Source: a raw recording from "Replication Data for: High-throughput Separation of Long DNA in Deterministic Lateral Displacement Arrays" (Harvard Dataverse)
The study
The authors drive purified, dye-stained DNA of several lengths by pressure through PDMS micropillar arrays. In DLD, particles above a critical size are pushed sideways by the pillars, while smaller ones follow the flow. They vary DNA length, concentration and flow speed. There are no cells or enzymes.

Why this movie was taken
It is one of a set for 5 kbp DNA at two concentrations (32.7 and 327 µg/mL) and several pressures, used to measure where DNA lies across the channel at the outlet. This is the high concentration at 500 mbar, about 3400 µm/s mean speed in the gaps. Buffer is 5x TE with 3% beta-mercaptoethanol and Pluronic. Grey is widefield fluorescence of YOYO-stained DNA; pillars are unstained. Pillar pitch is about 18 µm, gaps 2.8 µm, row shift 1/50. Sample enters along one side, beside DNA-free buffer; flow is inferred to run bottom to top. Single panel, 10x, 1.6 µm/pixel, field about 819 µm. Whole recording: 197 frames, 101.7 ms apart, 0.00 to 19.94 s, exposure 100 ms. DNA crosses many pillars per frame, so motion is blurred and apparent pattern motion may be aliased; single molecules cannot be followed. Flow start time is unknown. Contrast is fixed, gamma 0.7.

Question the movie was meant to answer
Where across the array does concentrated 5 kbp DNA exit at this flow speed, and does that position change over time?

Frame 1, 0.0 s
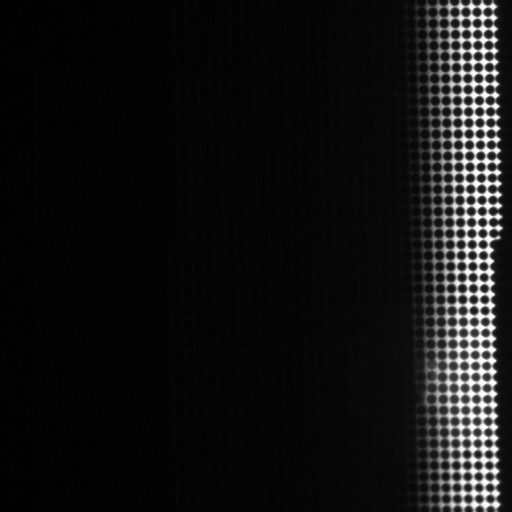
The system is a solution of long, flexible 5 kbp DNA coils pushed by pressure through a pillar array. The YOYO stain makes the DNA visible, so the unstained pillars appear as dark discs. In deterministic lateral displacement, coils below the critical size zigzag with the flow, while larger ones are bumped along the slightly tilted pillar columns. The usual empirical formula puts that size near 0.6 µm here, and a relaxed 5 kbp coil is probably close to it or just below. Strong flow can stretch or compress coils. For ten-fold longer lambda DNA, 400 µg/mL is about four times the overlap concentration [PMC10893274]; shorter coils overlap at higher concentration, so 327 µg/mL of 5 kbp DNA is probably near overlap and may behave somewhat elastically. The movie asks where this DNA exits and whether that position holds.

At the start, the DNA stream is already in place: it fills a band about seven or eight pillar columns wide against one side, leaving the rest nearly dark. Its outer edge is sharp and jumps by one column partway along, probably following the tilted array's boundary. The inner edge fades over several columns, suggesting graded mixing or partial displacement; clipping may hide gradients in the brightest part. Near the upstream inner edge, the DNA border is locally indented and nearby pillars look hazy, perhaps a flow disturbance or a deposit. One frame cannot decide.

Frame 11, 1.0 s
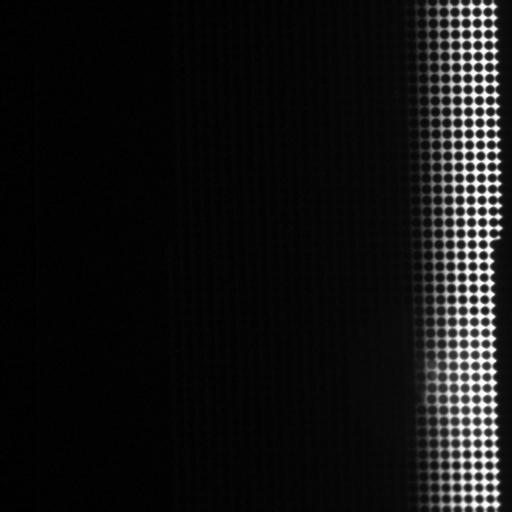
The DNA stream is holding its place. Its graded inner edge, its outer edge with the one-column jump and its width all stay within the same pillar columns over this second. At the stated gap speed, and allowing for slower flow in the wider spaces between gaps, roughly a field length or more of solution should have passed through. If so, incoming coils are repeatedly taking the same lateral paths, which fits a steady balance between feed and displacement. The frames don't show the flow itself. A 5 kbp coil probably diffuses only a micrometre or two in this time, so stopped fluid would look similar.

The indentation and hazy pillars at the inner edge also stay put, in the same shape. That favours something fixed to the array, such as trapped DNA, a deposit or a damaged pillar site, over a passing disturbance, though a standing flow pattern remains possible. No wave or sideways shift of the band is visible, but the 100 ms exposures would blur rapid fluctuations.

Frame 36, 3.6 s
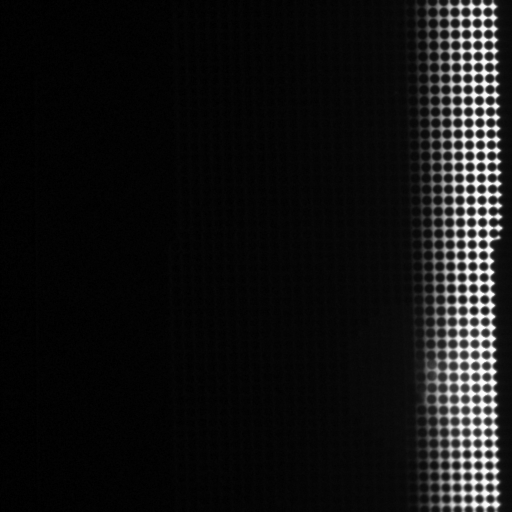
The DNA stream did not visibly change over these 2.6 s, but for the first time the flow shows itself. At about 2.9 to 3.2 s a faint fluorescent speck passes through the DNA-poor side, about 350 µm from the wall beside the DNA. It moves in the inferred flow direction, sits at one spot for about a tenth of a second, then moves on. It is too conspicuous for a single 5 kbp coil at this magnification, so it is probably a DNA aggregate or stained debris catching briefly on a pillar. Fluid is therefore moving, and the unchanging DNA band is probably a flowing steady state, not a stopped one.

Both edges keep to the same pillar columns, and the graded inner flank shows no dimming. DNA sitting still under continuous illumination would probably start to bleach, so this also weakly favours continual replacement by fresh coils. The hazy pillars and the indented border neither grow nor spread, so if DNA is stuck there, it is not visibly accumulating.

The geometry limits what this view can say about sorting. With a row shift of 1/50, even fully bumped coils would move sideways by only about one column across this field. The exit position must therefore reflect displacement built up mostly upstream, and the band's steadiness alone does not show whether these coils bump or zigzag.

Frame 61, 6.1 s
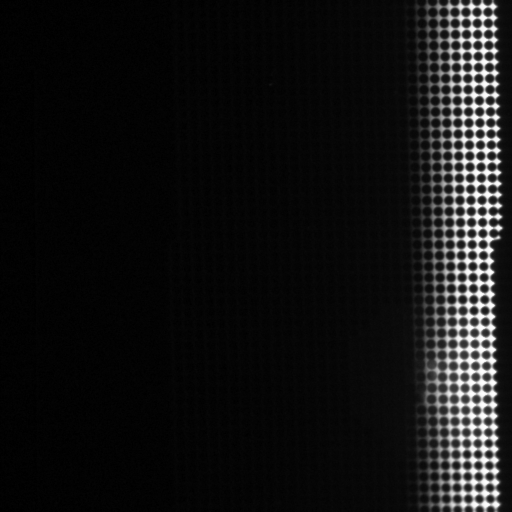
The DNA stream remains steady through 6.1 s, while a second bright speck traces the flow in the DNA-poor side, about 370 µm from the wall beside the DNA. It appears as a faint, long streak at about 5.4 s, shortens to a few gaps per frame by 5.6 s as it slows, stands nearly still at 6.0 s near the downstream end, and starts moving again at 6.1 s. It too travels in the inferred flow direction. This stop-and-go motion suggests a large aggregate or debris particle catching on pillars, which the far smaller coils need not do.

The band's edges stay in the same pillar columns and its flank shows no wandering, which bears on whether the solution's elasticity matters. Gap shear at the stated speed is a few thousand per second. A dilute 5 kbp coil probably relaxes in about a millisecond, and scaling down from the 1.43 s used for lambda DNA [PMC10893274] would give a few tens of milliseconds, so coils are probably deformed in the gaps. Yet concentrated lambda DNA forms large-scale waves in pillar arrays only at Deborah numbers above about 100 [PMC10603618, triangular pillars]; these shorter coils would probably reach only about 10. The absence of slow waves fits that, although fast fluctuations would be averaged out within an exposure.

The hazy pillars and indentation are also unchanged, and downstream the inner border returns to a regular line, so the disturbance is local.

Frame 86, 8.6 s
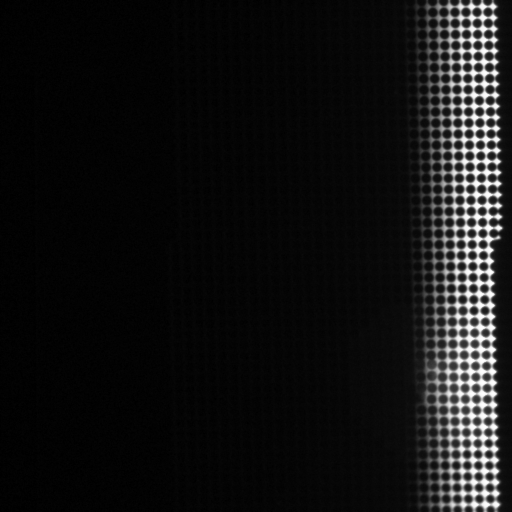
The DNA stream shows no visible change over these 2.5 s: both edges, the graded inner flank, the hazy pillars and the indentation all hold their form. The speck that had been caught near the downstream end is released and leaves the field at about 6.2 s, so the fluid keeps moving. At the stated speed, several field lengths of solution would have passed, so the exit position looks stable over that turnover.

The flank's persistence raises the question of what sets its width. It spans several columns, tens of micrometres, whereas a 5 kbp coil probably diffuses only several micrometres during ten seconds of transit. Unless the upstream path is very slow or long, simple diffusion seems insufficient. Coils may instead take a mixture of paths, some following the flow and others partly displaced, as expected near the critical size where deformation or crowding could vary each coil's effective size. Flow-driven spreading around the pillars or a graded inlet boundary could also contribute, and widefield glow may exaggerate the tail. The steady profile does not separate these explanations.

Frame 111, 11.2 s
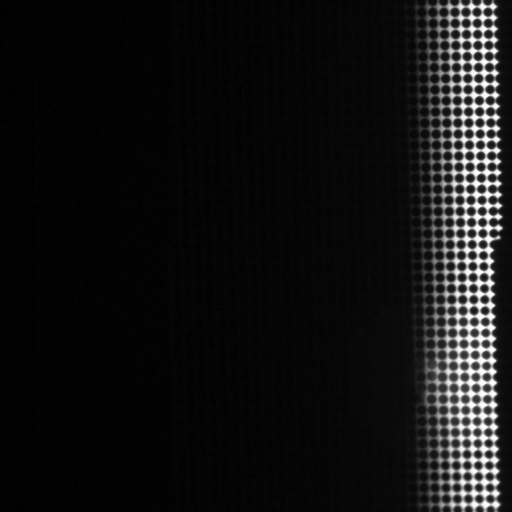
The DNA stream again shows no visible change. Its outer edge, graded inner flank and indented border keep to the same pillar columns, so by 11.2 s the exit position has shown no lasting drift. With fresh solution probably crossing the field many times, neither gradual clogging nor a slow change in the feed is evident, although saturation could hide small concentration changes in the stream's core.

The persistent haze offers more about the defect. The greyer pillars and the faint glow on the DNA-poor side belong to one disc with a sharp rim, about 240 µm across and centred on the hazy pillars. Inside it the pillars beside the stream's core look roughly two and a half times brighter than those farther downstream. DNA confined to the gaps would not explain this, and uneven illumination or scattered light would hardly end at a sharp rim. The likeliest reading is that a particle or damaged spot holds the PDMS off its sealing surface, leaving a circular, poorly bonded zone where a thin film of DNA solution lies over or under the pillars. Other recordings of this array, at other pressures and concentrations, show the same zone, so it is probably a feature of the device and not a product of this run. Since it neither brightens nor spreads noticeably, any trapped DNA is not visibly accumulating.

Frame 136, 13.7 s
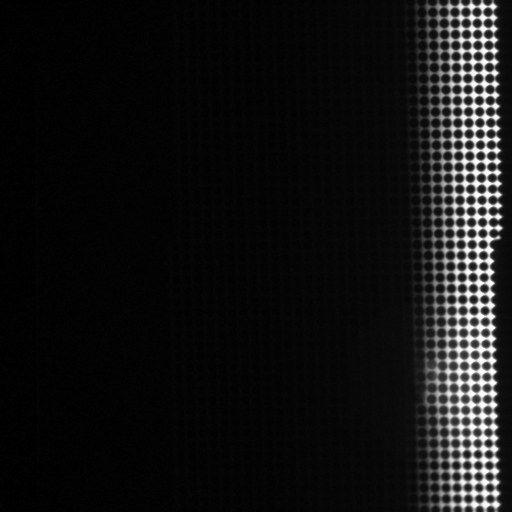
The DNA stream did not visibly change by 13.7 s: its outer edge, graded inner flank, indentation and hazy pillars all hold their places, with no variation beyond frame-to-frame flicker. The exit position has still shown no lasting drift.

The steady outer edge offers a clue to how the coils travel. The specks that passed earlier moved in the inferred flow direction, so the pillar columns do lean away from that side going downstream, and the one-column jump is where a new lane opens beside the boundary. Coils that were all fully bumped would stay in their own columns, leaving this new lane poor in DNA, yet it is bright as soon as it appears. At least some 5 kbp coils therefore probably cross between columns with the fluid, as zigzagging coils do. This is only suggestive, because clipping could hide partial depletion and boundary flow in such arrays often departs from the ideal.

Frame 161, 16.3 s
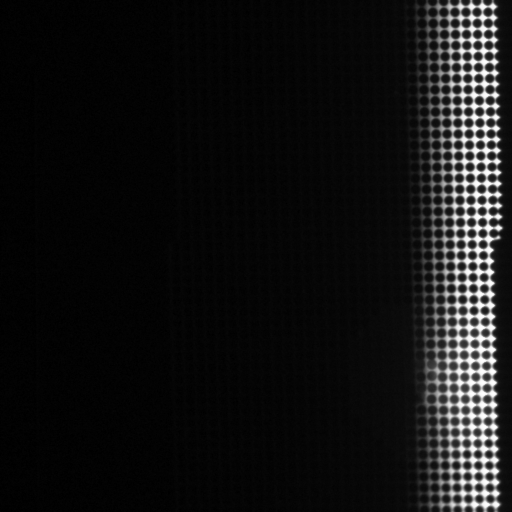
The DNA stream did not visibly change by 16.3 s: its outer edge, graded inner flank and indented border stay within the same pillar columns, so the exit position still shows no lasting drift.

The haze over the pillars at the indentation also keeps its brightness. Stained DNA permanently stuck there would probably have faded somewhat under sixteen seconds of near-continuous light, so the steady signal slightly favours DNA being renewed at that spot, for example solution leaking over poorly sealed pillars. Slow bleaching, or deposition balancing it, would look the same.

The inner flank offers a second clue to the coils' paths. It is about as wide downstream as upstream, so the coils do not measurably spread within the field. But it runs nearly parallel to the channel wall, while the pillar columns lean inward by close to a column over the same distance. Followed along any one lane, the flank therefore dims downstream and slips back by more than half a column. Fully bumped coils would have stayed in their lanes; coils carried with the fluid, zigzagging between columns, would slip in this way. Illumination weakens downstream too, but too little to produce the whole shift.

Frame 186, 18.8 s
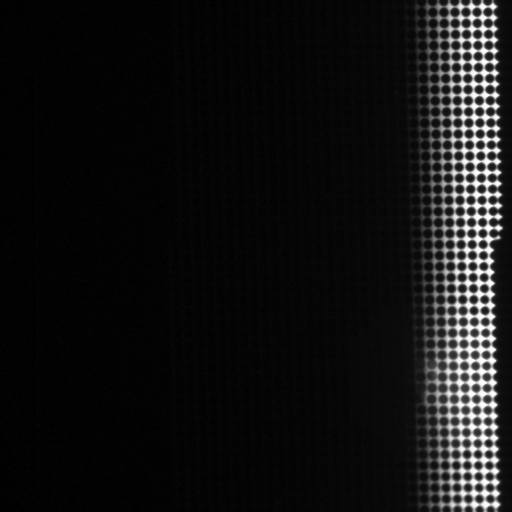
The DNA stream did not visibly change by 18.8 s. Both edges, the graded inner flank, the indentation and the hazy pillars hold within frame-to-frame flicker, so the exit position shows no lasting drift over nearly the whole recording.

The DNA leaves in a band roughly 85 µm wide at half its peak brightness, with a faint tail reaching about 140 µm from one side. The specks that passed earlier confirm the flow direction, so bumping would carry coils away from that side. DNA fed there and fully bumped along a long array should therefore have left the boundary, yet the brightest signal still lies beside it, and the flank runs parallel to the wall instead of along the leaning columns. Most 5 kbp coils have probably followed the fluid, zigzagging between columns, with a minority perhaps partly displaced into the inner flank. The remaining assumption is the feed side, which lies outside this view.

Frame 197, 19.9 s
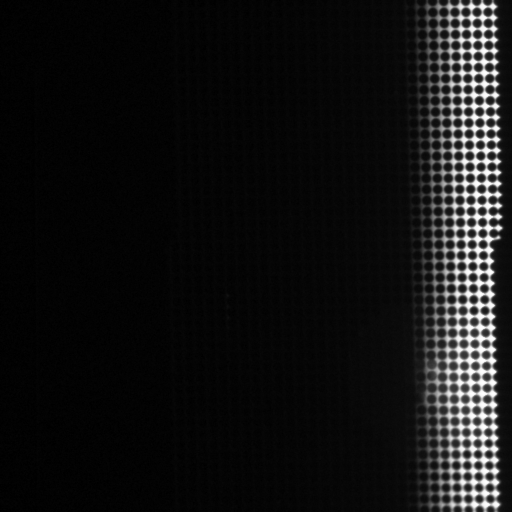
The DNA stream did not visibly change, and the recording ends with both edges, the graded inner flank, the indentation and the hazy pillars in the same pillar columns. Within this view, concentrated 5 kbp DNA therefore exits mainly beside one side of the array. Over 20 s its inner border moved by no more than about 0.3 µm.

The last three frames again show the flow itself. A speck enters from upstream at 19.7 s in the DNA-poor side, about 430 µm from the wall beside the DNA, covers roughly 180 µm in one frame, about 1.7 mm/s, and then slows sharply by 19.9 s. Fluid of the stated gap speed should move at about that pace once the wider spaces are included. Like the earlier specks it is probably a DNA aggregate or stained debris. Its place far from the DNA fits a large object bumped sideways, but it may instead have come in with the buffer.

The band's stability fits coils repeatedly taking the same paths, probably mostly zigzagging. Companion recordings of the same DNA show that the outcome is not fixed. At this pressure the ten-fold more dilute DNA also exits beside the wall. At 20 mbar the concentrated DNA spreads much farther inward, and the dilute DNA peaks about 85 µm from the wall. Slow flow thus seems to allow displacement or spreading that fast flow suppresses, perhaps because fast flow deforms the coils or leaves less time to diffuse.

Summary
Pressure drives flexible 5 kbp DNA coils through a tilted pillar array. Small coils should zigzag with the fluid, while coils above the critical size should be bumped along the pillar columns. YOYO fluorescence reports where the DNA is, but not individual paths.

At 0.0 s the DNA already fills a band beside one side of the array, about 85 µm wide at half its peak brightness, with a faint tail out to about 140 µm. Its outer edge is sharp, with a one-column jump, and its inner flank fades over several columns. Through 19.9 s these features stay in the same columns, with no visible waves or clogging; the inner border moves by no more than about 0.3 µm. A hazy, indented spot on the upstream inner border, inside a sharp-rimmed disc about 240 µm across, also persists.

The flow shows itself three times, when faint specks cross the DNA-poor side at 2.9 to 3.2 s, 5.4 to 6.2 s and 19.7 to 19.9 s. All move in the inferred flow direction, one at about 1.7 mm/s, and they slow or pause on the way. They are probably aggregates or debris. The unchanging band is therefore very likely a flowing steady state, and its undimmed flank agrees.

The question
The movie answers this largely. Concentrated 5 kbp DNA exits mainly beside one side of the array, with a weaker tail reaching inward, and that position does not change over 20 s. Clipping hides the concentration profile in the core, and 100 ms exposures hide rapid fluctuations. Coils probably zigzag in the main: the brightest signal stays at the wall that bumping would leave, and the inner flank runs parallel to the wall instead of along the leaning columns. The inlet is unseen, so the feed side is taken from the description. Companion recordings show what this movie alone cannot: ten-fold more dilute DNA exits in nearly the same place at this pressure, whereas at 20 mbar the concentrated DNA reaches much farther inward and the dilute DNA peaks about 85 µm from the wall.

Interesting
First, the DNA's inner flank spans tens of micrometres, probably more than diffusion alone would give at this speed. It is two to three times wider in the companion recordings at 20 and 50 mbar, so some of the spreading probably depends on transit time, but mixed paths near the critical size, a graded inlet or widefield glow could contribute. Confidence is high that the flank is real and low for its cause. Unclipped profiles from inlet to outlet, with a small passive dye and shorter DNA alongside, would test this.

Second, the sharp-rimmed disc around the hazy pillars appears in all the companion recordings too, so it is probably a device defect: perhaps PDMS held off its sealing surface by a particle, with a film of DNA solution over or under the pillars. Confidence is high that it is fixed and moderate for the cause. Confocal sections and a DNA-free rinse would test it.

Third, followed along any one lane, the inner flank slips back toward the wall by more than half a column, and the lane that opens at the outer-edge jump is bright immediately. Both suggest coils crossing between columns as zigzagging coils would. Confidence is moderate, because the core is clipped, illumination is uneven and boundary flow can be irregular. Dilute DNA filmed at high speed would show the crossings.

